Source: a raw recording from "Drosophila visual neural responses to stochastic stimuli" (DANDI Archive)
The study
The authors alter ion channel expression in single cell types of the fruit fly's motion-detection circuit to ask how the timing of their signals sets the speed tuning of motion detection. Direction-selective T4 (light edges) and T5 (dark edges) cells compare signals from neighbouring points in space; T4 receives excitation from Mi1 and Tm3 and inhibition from Mi4 and CT1.

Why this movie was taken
One of many recordings across genotypes, not chosen for what it shows; it may be uneventful. This living female overexpresses the potassium channel slowpoke in Mi1. T4 and T5 in the optic lobe carry GCaMP6f (brighter as calcium rises); two-photon, 930 nm. Left: fluorescence, fixed contrast. Right: dF/F against each pixel's 25th percentile in this clip, -34.2% (black) to +162.6% (white). Clip 0-59.69 s, 195 frames, each averaging 4 raw frames (about 0.31 s at the stated 13 Hz; a header says 3 Hz, taken as an error). It covers raw frames 1-780 of 12762. Stimuli shown during the clip are not stored; stripes or uniform flicker are probably stray stimulus light. Stored frames appear motion-corrected, so black margins and jumps can occur. Scale not recorded; orientation uncertain; no structures labelled.

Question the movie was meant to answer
When and where does calcium change in T4 and T5 during the session when Mi1 overexpresses slowpoke?

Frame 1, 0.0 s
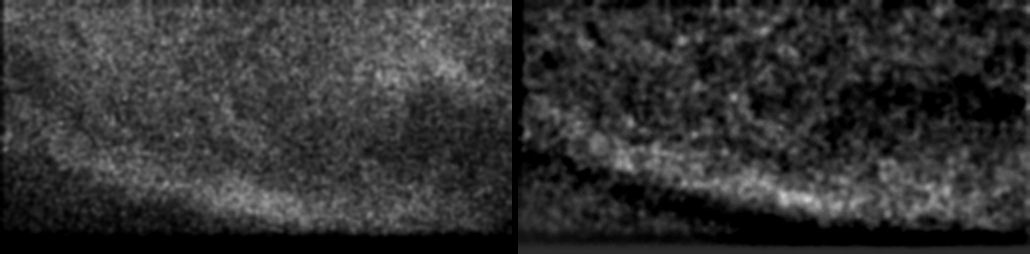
T4 and T5 are the first direction-selective neurons in the fly's ON and OFF motion pathways. T4 dendrites lie in medulla layer 10 and T5 dendrites in the lobula, and both send axons to the four lobula plate layers, one per preferred direction. Each T4 cell compares signals from neighbouring points in space, with excitation from Mi1 and Tm3 and inhibition from Mi4 and CT1, so the timing of each input helps set the speed it prefers. Slowpoke is a calcium-activated potassium channel. Extra copies in Mi1 could repolarise it sooner and shorten its drive to T4, while T5, which Mi1 does not feed directly, should be less affected.

At the start, GCaMP6f fluorescence is dim and diffuse through the neuropil and somewhat stronger in a curved band along the tissue edge, probably a layer of packed T4/T5 processes, though nothing here identifies it. That band also sits above its own low reference level, which could mean calcium is raised in many neighbouring cells. However, the dark strip just outside it is what a small tissue shift would produce, so this frame cannot establish a response. No single arbour or column stands out, and the stimulus is unknown.

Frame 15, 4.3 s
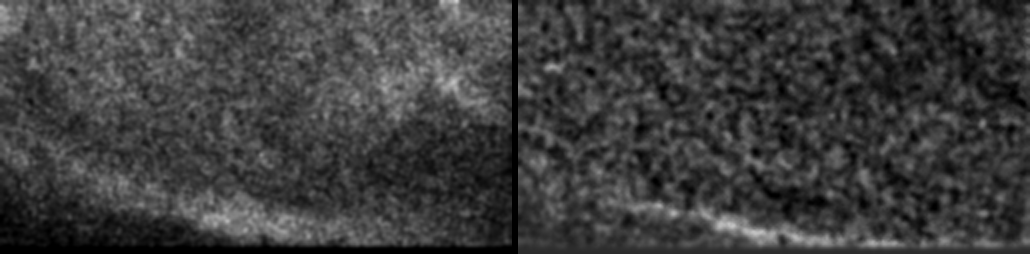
T4 and T5 show no calcium rise that can be separated from tissue movement in these four seconds. The raised signal along the curved band fades by 0.6 s, quick enough for GCaMP6f decay, but the dark strip outside it fades too and the band itself stays about as bright. By 4.3 s the whole band sits farther outward, and only a thin outer rim rises above reference, where labelled processes now cover what is usually dark background. This supports displacement over the calcium rise I allowed for at 0.0 s. The brain is probably drifting in the living fly, from muscle activity or slow settling.

The inner neuropil stays at noise level, with no arbour or column lighting up and staying lit. In other recordings T4 and T5 are quiet without motion, so a blank screen or poorly matched stimulus could explain this. The silence therefore says nothing yet about slowpoke in Mi1.

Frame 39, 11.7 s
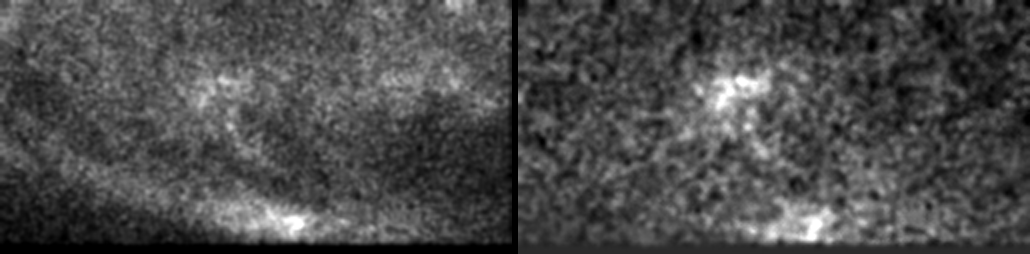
A local group of T4/T5 cells raises its calcium here, the first convincing response of the clip, and it is already moving. The inner neuropil stays at noise level through 10.5 s while the band's outer rim waxes and wanes with small tissue shifts. At 11.1 s the band rises near the end where it leaves the field, on the side of the far-side processes, and by 11.4 s the active stretch has moved inward with a faint inner glow. By 11.7 s a patch deep in the neuropil and a band segment farther from those processes are both well above reference and brighter in raw fluorescence, with a faint, thin trail running from the inner patch toward the band. Sideways drift would not light an inner patch with no bright neighbour, although a focus change could add a little because the bright process on the far side dims.

The trail suggests that the two patches may be dendrites and axon terminals of the same cells, joined by their axons. Because these neuropils map visual space, such a confined, advancing response would fit a stimulus crossing a small part of the visual field. T4 and T5 cannot be separated here, so any effect of slowpoke in Mi1 remains untested.

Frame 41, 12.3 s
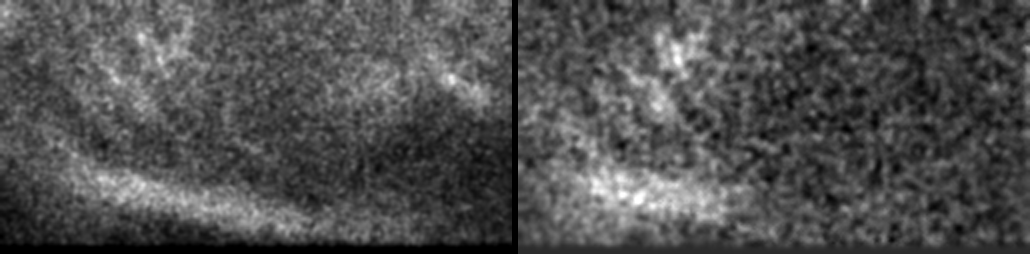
A wave of calcium is sweeping through neighbouring T4/T5 cells, probably as an edge or bar crosses the part of visual space they map. The band segment that was brightest at 11.7 s drops back to near reference by 12.3 s, while successive segments farther along brighten in turn. The inner patch moves the same way over a shorter distance and breaks into thin, slanted streaks, perhaps processes of separate cells or columns.

Each site is bright for only about 0.3 to 0.6 s, which fits GCaMP6f reporting brief activation in one group of cells after another. The band itself stays roughly in place, and the far-side process regains its brightness, so a focus change now explains little of this. Stray light is also unlikely, since the tissue between the two sites stays mostly dim, though the faint glow just outside the band could be scatter or slight movement. The stimulus, its direction and any effect of slowpoke in Mi1 remain unknown.

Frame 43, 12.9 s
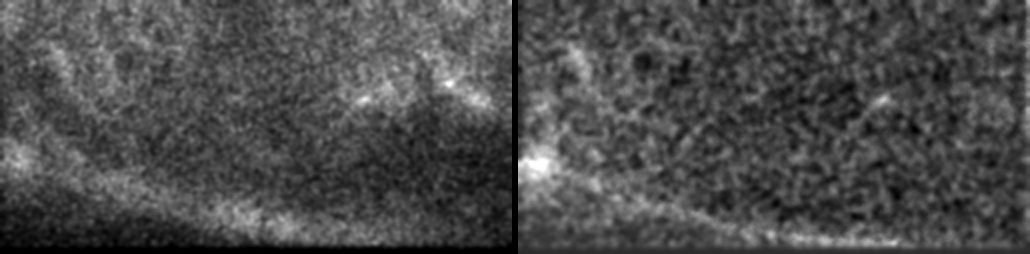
The calcium wave keeps moving through neighbouring T4/T5 cells and is now leaving the imaged part of the map, at the end of the band away from the far-side processes. In the band, the active stretch moves on at 12.6 s, and by 12.9 s only a compact, strong focus remains where the band exits the field. The inner response travels the same way, fading to weak streaks and then reappearing as one slanted streak farther along. This parallel progress supports two linked maps of the same visual space, perhaps dendrites and terminals, but does not prove that they belong to the same cells.

Segments bright at 12.6 s have lost about half or more of their rise 0.3 s later, a pace close to GCaMP6f decay, so each group's activation is brief, as when an edge passes. The focus looks compact partly because the field cuts it off.

The thin rim along the rest of the band, and a round spot newly below reference in the inner neuropil, probably reflect a small tissue shift. The same shift could explain the small bright spot in a far-side process. It does not follow the wave, so I would not call it a response.

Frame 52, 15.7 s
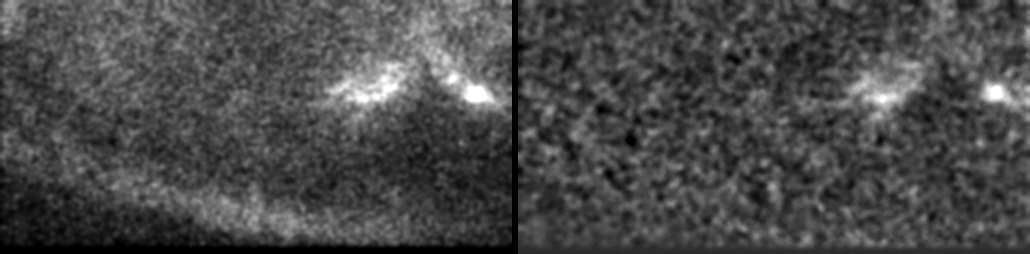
The first group of T4/T5 cells falls silent, and a different group probably becomes active in the two far-side processes. The wave's last traces, in the band and inner neuropil, are almost gone by 13.5 s and near noise level by 13.8 s. The compact focus in the process farther from the inner neuropil is already rising by 13.2 s, and from 14.2 s both far-side processes are above reference and brighter in raw fluorescence. The nearer process dips slightly, then strengthens by 15.4 s, when a thin streak extends along it toward their junction. By 15.7 s that response is broader, while the other remains a compact focus.

Sideways drift explains this poorly, because the band's displaced rim has faded just as the signal strengthens; a local focus change is still possible. Unlike the wave, this activity builds in place for over a second, perhaps from sustained or repeated drive to cells mapping another part of visual space or preferring another direction.

The small spot I dismissed at 12.9 s lies at one of these sites, so it may have been a brief earlier activation. T4 and T5 remain inseparable here.

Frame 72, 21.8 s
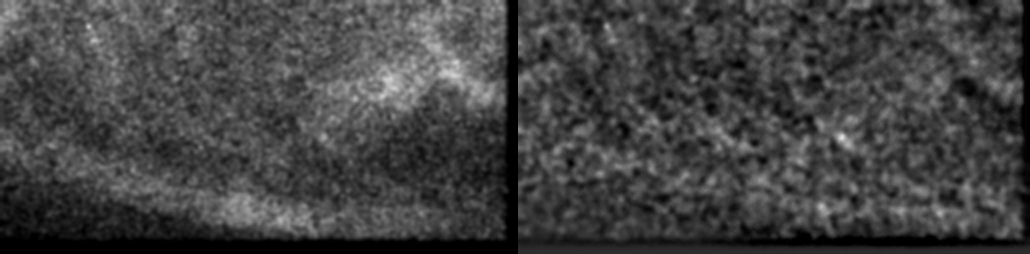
The second T4/T5 response peaks and then winds down, but tissue movement mixes with its end. The broader activity, in the process nearer the inner neuropil, peaks at 16.3 s, falls to about half by 16.9 s, holds there to 17.8 s and is near noise by 18.5 s. The compact focus in the other process stays strong through 16.9 s and then dims over several seconds. This decline over a second or more outlasts what GCaMP6f decay alone would give after one brief activation, so drive to these cells may be tapering off, with the two groups ending separately.

The focus weakens at 18.8 s, partly recovers near 20 s, and drops abruptly between 21.2 and 21.5 s. Both the dip and the loss coincide with frame shifts that leave a blank margin beside it, and at 21.8 s the processes also look dimmer and blurred, with a spot below reference. This probably reflects sideways and focus shifts, not changes in firing. I therefore gave movement too little weight at 15.7 s: it may explain part of that sustained signal. The remaining neuropil shows no new wave, and the weak specks at 21.8 s are too small to call responses.

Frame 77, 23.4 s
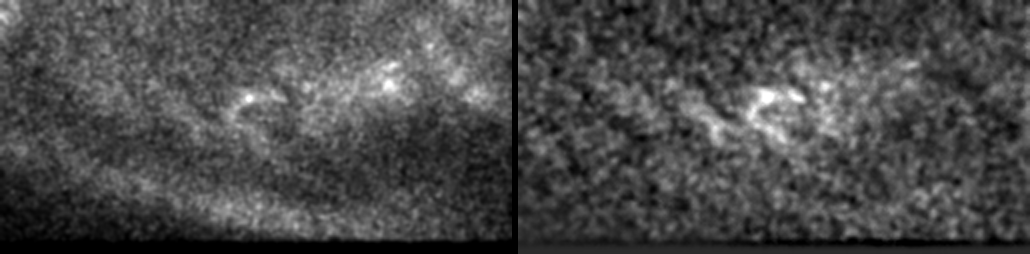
A new group of T4/T5 cells raises its calcium abruptly here, at a site that only overlaps the margin of the first wave's inner patch. The inner neuropil shows only brief specks through 23.1 s. By 23.4 s a hook-shaped set of processes is well above reference, just beyond the tip of the far-side process nearer the inner neuropil. A separate slanted streak lights on the hook's other side, and a weaker rise runs along that process toward the junction. Raw fluorescence brightens too, and onset within one 0.3 s frame fits GCaMP6f's rise to a sudden shared drive.

Sideways drift is a poor explanation, because the band stays in place and near reference. A focus change that brings these fine processes into view remains possible from a single frame. The quiet band also sets this apart from the first wave, so these cells may lie in another layer, or belong to the other of the two cell types: T4 answers brightness increments and T5 decrements (PMC5582866). Progression to neighbours in the next frames would favour a moving stimulus.

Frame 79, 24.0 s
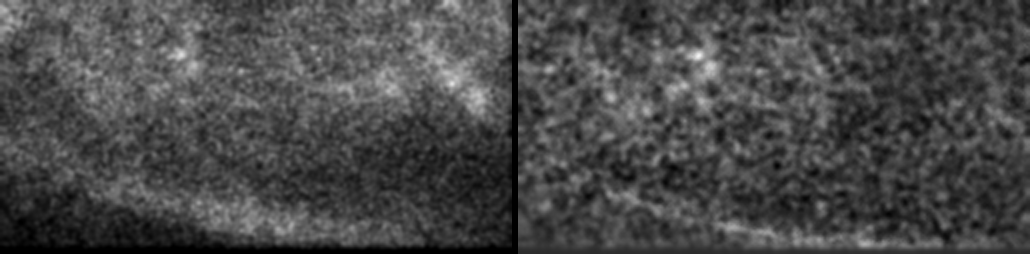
A second, inner-only wave of calcium is crossing neighbouring T4/T5 processes, so the response proposed at 23.4 s is real and moving. The rise along the far-side process nearer the inner neuropil is strongest at 23.4 s and has faded to near noise by 24.0 s. The hook gives way at 23.7 s to a cluster of foci in a diffuse glow, while two slanted streaks farther from that process brighten. By 24.0 s the cluster has largely faded and only weak activity remains, in the streaks' region and at a pair of foci beyond the cluster. The active zone thus moves away from the far-side processes, the same direction as the first wave, in about 0.6 s, as a moving edge or bar would drive it.

The tissue shifts slightly at 24.0 s, when the band's outer rim reappears, and that may hasten the fading. It cannot explain the advance, which is many times larger than the displacement. The loss of most signal within 0.3 s is steep but within the range of a brief activation followed by GCaMP6f decay.

The band itself shows only this rim. If the band holds one cell type's dendrites, this event could belong to the other type, but nothing here labels them.

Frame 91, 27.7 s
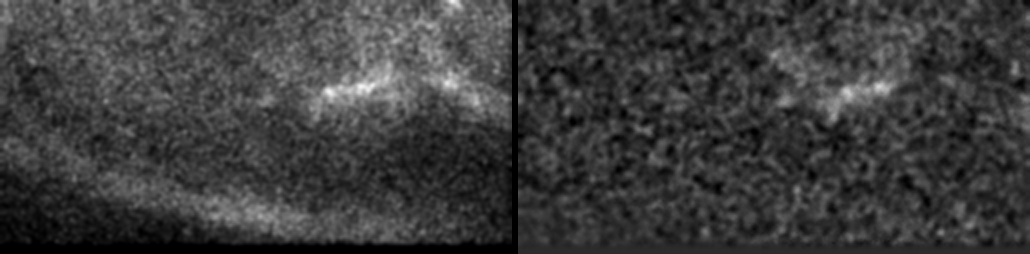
T4/T5 processes in the far-side branch nearer the inner neuropil probably raise their calcium again, at the site that responded around 15 s. This branch brightens above reference at 25.2 s, falls partly back by 25.8 s, then returns as a thin, beaded streak at 26.5 and 27.1 s. By 27.7 s the response is broader, with a weaker glow reaching into adjacent neuropil. The beads could be varicosities or processes of neighbouring columns.

The early flicker may partly be movement, since the band's rim and margins also change. By 27.7 s, however, the rim has faded while the signal widens, and the other far-side branch stays near reference, so renewed drive to one local group is more likely. No orderly spread is evident, unlike in the brief inner wave just before, whose last trace in the inner neuropil is gone by 24.6 s. This slower, in-place activity may follow a different input, or a state of these cells that outlasts any single passing edge.

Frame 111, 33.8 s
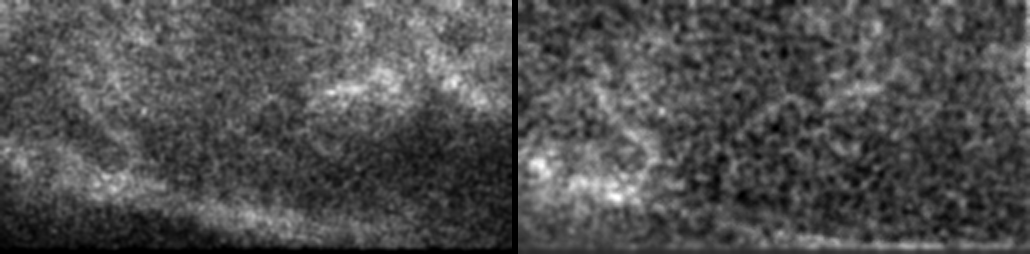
T4/T5 cells at the band's end away from the far-side processes raise their calcium here, at the place where the first wave left the imaged map. That stretch stays near reference through 33.2 s. At 33.5 s only the part at the edge of the field rises, and by 33.8 s strong foci and a diffuse glow reach well along the band, brighter in raw fluorescence too. A thin, curved trail joins it to a weaker rise in the inner neuropil, again suggesting axons linking two linked maps. The band's displaced outer rim, growing since 31.7 s, shows tissue movement, but a rim cannot account for signal across the band's thickness and inside it. The spread inward from the field's edge suggests a stimulus entering this part of visual space from the side where the first one left.

Meanwhile the branch nearer the inner neuropil stays active as a sharp streak through 29.8 s and fades by 30.8 s, supporting real local drive. A spot just beyond its tip outlasts it until 31.7 s, perhaps a separately driven cell or varicosity. Slight blurring at 30.8 s means a focus shift may exaggerate the branch's drop.

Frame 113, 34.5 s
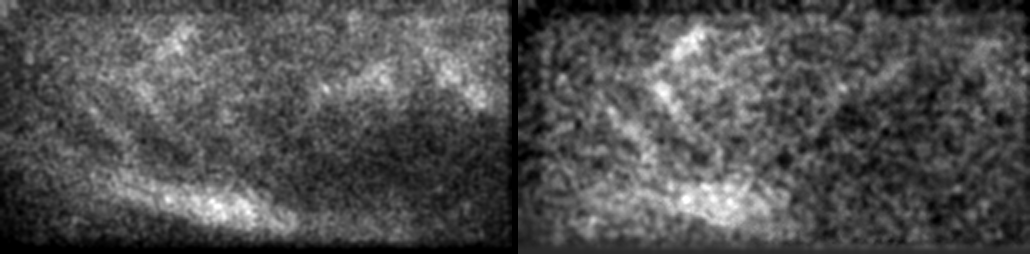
A second wave of calcium is travelling through neighbouring T4/T5 cells, and it runs opposite to the first: toward the far-side processes, not away from them. The stretch of band active at 33.8 s gives way to a much stronger one beside it at 34.2 s. By 34.5 s the peak has moved well along toward the far-side processes, leaving a weaker glow behind. The far-side processes barely move, so the small shift revealed by the new margins cannot explain this advance.

Inner processes follow. Two parallel streaks light at 34.2 s, one reaching the active band, then dim as an oppositely slanted streak brightens deeper in the neuropil. A faint trail now runs from the second streak toward the band's new active stretch, strengthening the idea that axons link two maps of visual space.

An edge or bar moving the other way is the likeliest drive. Each T4 or T5 subtype prefers one direction (PMC5582866), so the two waves probably engage different subtypes. The lower peak at 34.5 s may partly reflect blur, and slowpoke's effect remains untested.

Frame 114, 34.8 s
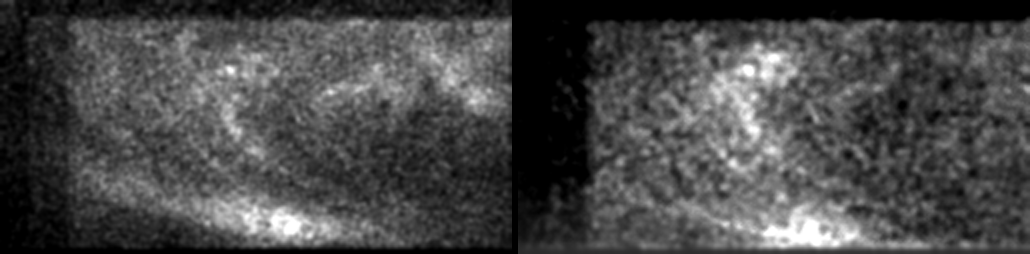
The second calcium wave keeps advancing through the T4/T5 map, recruiting the next group of cells in both sites within about 0.3 s. The band's peak moves farther toward the far-side processes' end, while the stretch active at 34.5 s falls. The inner response advances a similar distance, its earlier streaks giving way to a cluster of foci and a slanted, beaded process in a weak glow. The blank margin has grown, but the far-side processes hold their place, so a sideways shift of the whole tissue cannot explain this advance.

The matching progress again favours two linked maps of visual space, although only weak, scattered foci now lie between them, so the axon link gains little. About 22 s after the first wave, the same stretch of band is crossed in the reverse direction. It therefore probably holds cells with opposite preferred directions. That would suit a dendritic layer, since all four T4 subtypes occur in every column with intermingled dendrites in medulla layer 10 (PMC13096777). Two unresolved lobula plate layers, or weak direction selectivity, could give the same picture.

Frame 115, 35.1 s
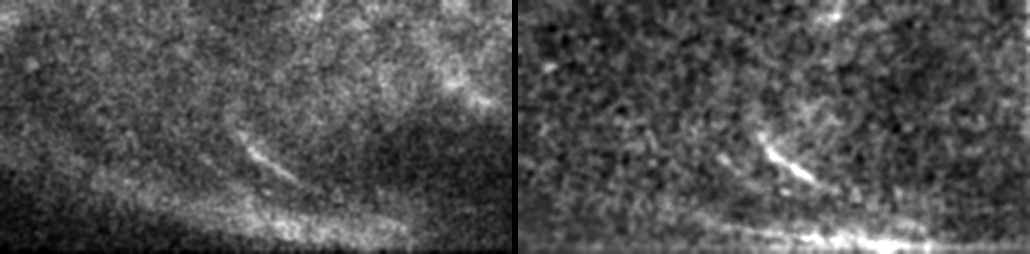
The second calcium wave passes on to the next T4/T5 cells and is beginning to leave the imaged map, at the end of the band where the first wave came in. The band segment that peaked at 34.8 s dims sharply, while the strongest rise over reference moves farther along, thin and hard against the edge where the band exits. Inside, the cluster of foci falls to near noise, and one sharp, slanted process lights farther along and closer to the band. Its line points toward the band's active stretch without visibly reaching it, so it could be an axon carrying activity between the two maps, or a dendrite of the next column.

Movement mixes in here: the blank margins vanish and the far-side branch nearer the inner neuropil becomes indistinct, so a focus change may sharpen the streak and hasten the cluster's loss. Part of the band's thin rise may also be displaced rim. The matched advance still favours a passing edge or bar.

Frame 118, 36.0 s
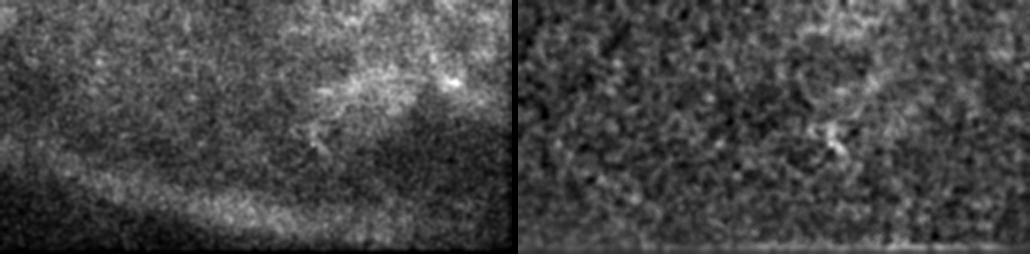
The second wave has left the imaged T4/T5 map, and the cells behind it have returned to rest. The strong slanted process is gone by 35.4 s, and the band is near reference except for a thin rise where it exits the field, which fades to almost nothing by 36.0 s. GCaMP6f rarely loses so strong a signal completely within 0.3 s, and the far-side processes look blurred at 35.4 s, so a focus shift probably hastened the loss. The band's lingering rise may likewise be partly displaced rim.

By 36.0 s a small forked process shows a modest rise near the tip of the far-side branch nearer the inner neuropil, farther along the wave's path. It could be a late recruit, but about 0.6 s of near-noise separates it from the slanted process, and the branch sharpens at the same moment, so refocusing is as likely. Another patch, at the neuropil's cut-off far edge, broadens at 35.4 s and then weakens, perhaps a brief separate response.

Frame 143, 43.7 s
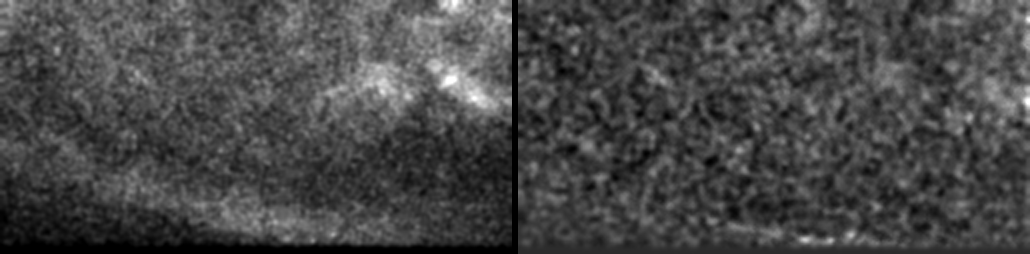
The T4/T5 map carries no new wave after the second one, but the far-side branch nearer the inner neuropil is probably active for about two seconds. This branch rises by 36.0 s, stays raised along its length and brighter in raw fluorescence to 38.2 s, and is weaker at 38.5 s. A spot just beyond its tip brightens with it at 37.8 and 38.2 s, at the site that outlasted the branch around 31 s. Smaller returns of the branch near 39.7 and 43.4 s could be renewed drive or refocusing. As at 15 and 28 s, this activity builds in place and does not travel.

The forked process is gone by 37.2 s with no neighbour lighting beyond it, which weakens the case for a late recruit. A thin, slanted inner process instead comes and goes at one site between 37.2 and 43.7 s. It could belong to a sporadically active cell, but a fine process crossing focus is at least as likely, because the band's displaced rim strengthens from 40.0 to 42.5 s. The bright focus that grows at the neuropil's cut-off far edge from 37 to 42 s, and the rise along the outer edges of both far-side branches at 42.5 s, also look like tissue moving into view. No new wave appears by 43.7 s.

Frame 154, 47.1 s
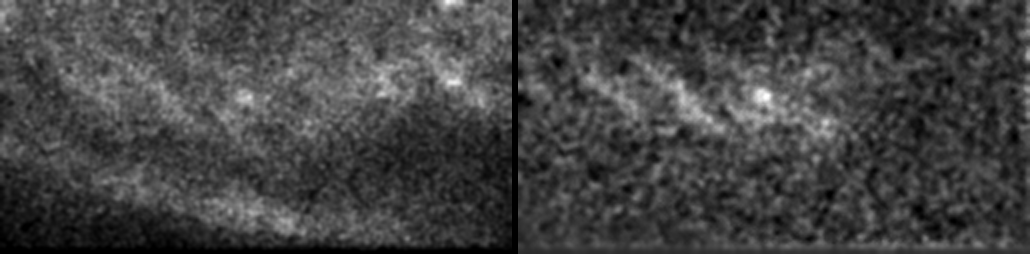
Neighbouring groups of T4/T5 cells raise their calcium in quick succession here, in another inner-only response. The inner neuropil stays near noise level through 46.5 s. At 46.8 s slanted streaks light first, in the part of the neuropil away from the far-side processes. By 47.1 s those streaks persist while a compact round focus and a diffuse glow appear beyond them, reaching nearly to the far-side branch. Raw fluorescence brightens too, most clearly at the focus, perhaps a varicosity or a process seen end-on. The active zone is therefore growing toward the far-side branch, the direction of the second wave and opposite to the inner wave at 23.4 to 24.0 s.

The band stays near reference, unlike in either band wave, so these cells may lie in another layer or be the other cell type, T5 if the band holds T4 dendrites. A focus change could contribute, since the far-side processes look dimmer, but it explains the ordered spread and wide glow poorly. The same general region answered at 23.4 to 24.0 s, which suggests that one set of columns is swept both ways by edges or bars of the same kind.

The thin, slanted process reappeared at 44.9 s roughly in line with one streak, while the band's rim was displaced, so movement remains its likeliest cause there.

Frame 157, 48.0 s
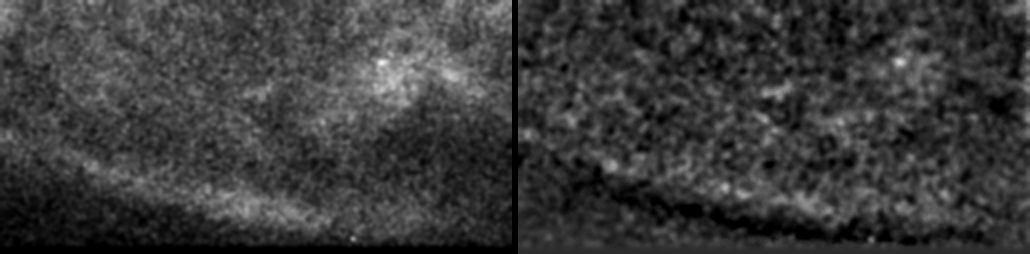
The T4/T5 cells active at 47.1 s return to rest within about 0.6 s, as the response reaches its last members at the far-side branch. By 47.4 s the streak farthest from that branch is gone, the second streak's end, the round focus and the diffuse glow persist weakly, and the branch nearer the inner neuropil now brightens at a compact focus. By 47.7 s only a small spot near the branch remains. The order, streaks first, then the focus and glow, then the branch, is the reverse of the inner wave near 23.7 s, where the branch lit first. Fading in place at each site fits GCaMP6f clearance after a brief activation, so an edge or bar moving in the second wave's direction is the likeliest drive.

The branch's weaker glow at 48.0 s is less trustworthy: a dark strip now lines the band's outer edge, so the tissue has shifted inward. A short inner process visible at 47.4 and 48.0 s but not between is probably crossing focus.

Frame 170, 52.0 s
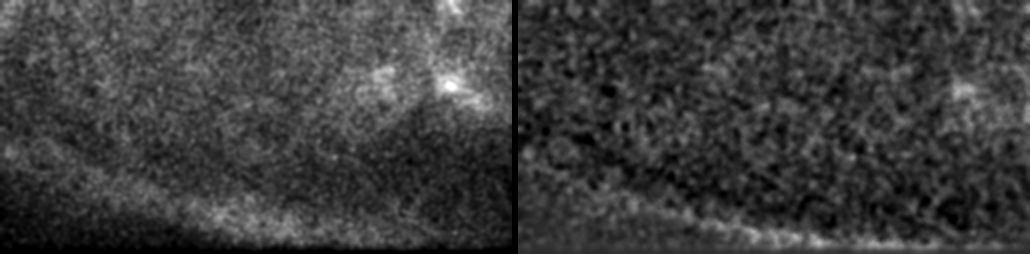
No new wave crosses the T4/T5 map here; activity stays limited to a short inner process and the far-side branch nearer the inner neuropil. The short process is clearest at 48.6 s, with a fainter streak deeper beyond it. It weakens at 49.8 s, returns at 50.8 and 51.4 s, and is gone by 52.0 s. It stays visible while the band's dark strip largely fades, so one cell with repeated or raised calcium is more plausible than my passing focus-crossing at 48.0 s. Yet it vanishes just as the band's outer rim reappears, so movement at least hastened the loss.

The branch shows a small focus at 49.2 s that becomes a short streak by 51.4 s. At 52.0 s the branch fades while the other brightens, but the same shift could cause that swap. The events that travelled came roughly every 11 to 13 s, two moving away from the far-side branches and then two toward them, so this quiet stretch is probably another pause between stimuli.

